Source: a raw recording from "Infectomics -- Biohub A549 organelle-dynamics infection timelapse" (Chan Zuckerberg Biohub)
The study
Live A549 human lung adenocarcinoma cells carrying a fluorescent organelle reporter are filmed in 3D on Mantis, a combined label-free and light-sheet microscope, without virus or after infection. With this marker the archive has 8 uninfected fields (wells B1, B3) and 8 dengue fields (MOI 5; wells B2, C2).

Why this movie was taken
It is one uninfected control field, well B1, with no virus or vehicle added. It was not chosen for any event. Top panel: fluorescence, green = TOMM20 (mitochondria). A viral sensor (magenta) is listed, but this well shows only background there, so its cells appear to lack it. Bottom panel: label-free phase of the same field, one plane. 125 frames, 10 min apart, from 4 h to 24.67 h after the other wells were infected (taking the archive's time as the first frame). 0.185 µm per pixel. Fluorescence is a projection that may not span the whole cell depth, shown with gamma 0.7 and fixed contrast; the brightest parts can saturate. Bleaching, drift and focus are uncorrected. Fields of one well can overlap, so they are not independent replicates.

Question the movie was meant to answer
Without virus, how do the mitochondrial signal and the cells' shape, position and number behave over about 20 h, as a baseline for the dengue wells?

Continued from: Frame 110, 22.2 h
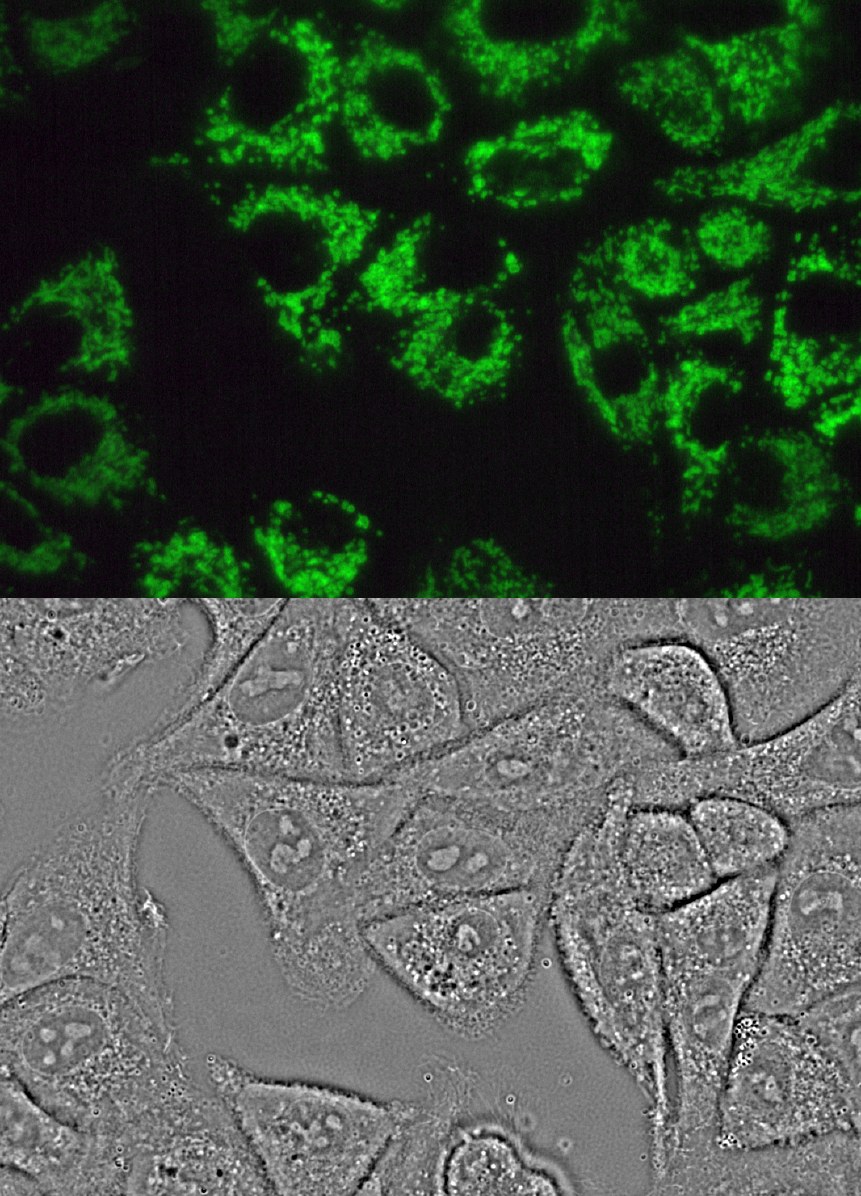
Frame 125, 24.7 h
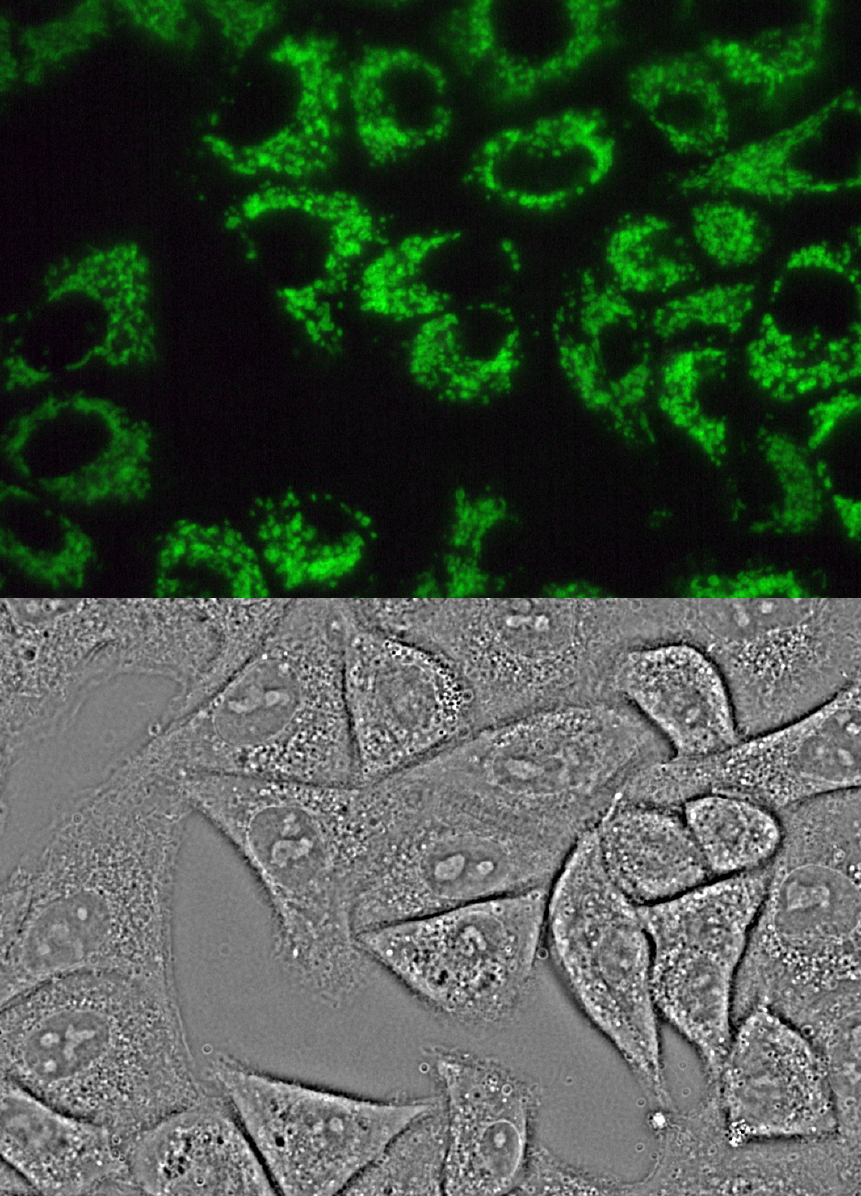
The lower-edge cell completes cleavage: at 22.3 h two bodies lie side by side, one in the field and one cut by its edge, and both re-spread by 22.5 h, confirming the furrow. By 22.7 h the visible daughter is angular, with a mitochondrial ring. The ring opens by 23.3 h into a one-sided strip, and by 24.7 h the cell has flattened around a nucleus with nucleoli. Mitochondria again reform a ring before polarising.

In the crowded group, the slender cell and its neighbour separate along their tails, opening a gap probably through retraction. The pair born by 16.7 h is still compact about eight hours later, but its left member's mitochondrial ring opens into a crescent. The central division's lower daughter still holds its mitochondria mostly on its outer side, 13 hours after birth. The migrating left cell stops ruffling and holds a smooth, arched edge, perhaps under tension between attachments. Dark vacuoles coalesce again in the thick central cell at 23.7 to 24.3 h. A vacuolated lower-left cell thickens; mitosis is unproven.

The uninfected baseline thus ends with living, perinuclear networks, repeated division and constant shape change, without field-wide mitochondrial collapse, although many networks are now made of rounded pieces more than threads.

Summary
The A549 cells cycle between spread interphase and rounded mitosis, and their mitochondria are reorganised with each change. In interphase, TOMM20-labelled mitochondria form perinuclear rings or crescents. Edges ruffle, retract and switch direction, and mitochondria usually enter new protrusions later, probably along microtubules. At mitosis the cell rounds on retraction fibres, its network breaks into short pieces, and both daughters inherit mitochondria. Cleavage follows rounding by roughly 20 to 30 minutes. Daughters stay joined by a midbody bridge for about 1 to 1.8 h where it can be followed, while they rebuild nuclei and spread; threads then re-form, probably by fusion.

Seven cleavages are visible: by 4.2, 7.2, 11.5, 14.8, 15.0, 16.7 and 22.3 h. Cells cut by the margins also round on fibres and re-spread near 18 and 19 h at the top, and probably near 12.2 h at the upper right; these are likely mitoses with no cleavage seen. Several other contractions reversed without division. One cell migrated into the left-hand gap between 18 and 20 h. By 24.7 h the field is more crowded, and the last crowded pair is still compact.

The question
The movie answers this partly. Shape changes constantly, many cells hold their position while probing, a few translocate, and number rises through division and entry across the margins, from about 20 cells in view at 8 h to about 30 at 24.7 h (counted by eye, including cut cells). Networks stay perinuclear and fragment in individual cells at mitosis (11.0 and 14.7 h), with no field-wide loss. The morphology baseline is not flat: the share of clearly elongated mitochondrial pieces falls gradually from about 27% at 6 to 8 h to about 18% after 22 h, with unchanged sharpness. Two more fields of this well and one of the other uninfected well drift the same way, to about 19 to 21%. Mean TOMM20 brightness within labelled areas falls by about a fifth, again in all four uninfected fields, while the labelled area grows. Bleaching, reporter dilution and projection depth cannot be separated, and single frames (7.2, 11.2 and 16.2 h) are defocused. Cells were not tracked systematically.

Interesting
1. Mitochondria become more granular over the movie without virus. Because the drift is shared by four uninfected fields at steady focus, I am fairly sure it is real but unsure of its cause: fission or swelling from light exposure, crowding or nutrient depletion. Dengue is known from other work to impair mitochondrial fusion (PMC4696832), so a late granular network alone would not show infection; the dengue field examined also drifted, to about 22%. Compare with unilluminated fields fixed at the same time, and add a membrane-potential dye.

2. The central division's daughters gathered their mitochondria on opposite outer sides by 12.2 h. The upper one closed its ring only by about 22 h, and the lower one was still one-sided at 24.7 h, whereas the crowded daughters born by 15.0 h formed rings. Centrosome position or neighbour contact may set the pattern. The difference is clear, but it rests on few divisions. Label centrosomes and microtubules, inhibit dynein, and vary crowding on micropatterns.

3. The thick cell beneath the central daughters carried conspicuous dark vacuoles from 13.0 h, which shrank, enlarged and regrouped repeatedly, with the largest patches at 23.7 to 24.3 h, and it never divided. They could be macropinosomes, swollen endolysosomes or lipid bodies. I am confident they change, but not of their identity. Test with fluid-phase dextran, LAMP1 and a neutral-lipid dye.

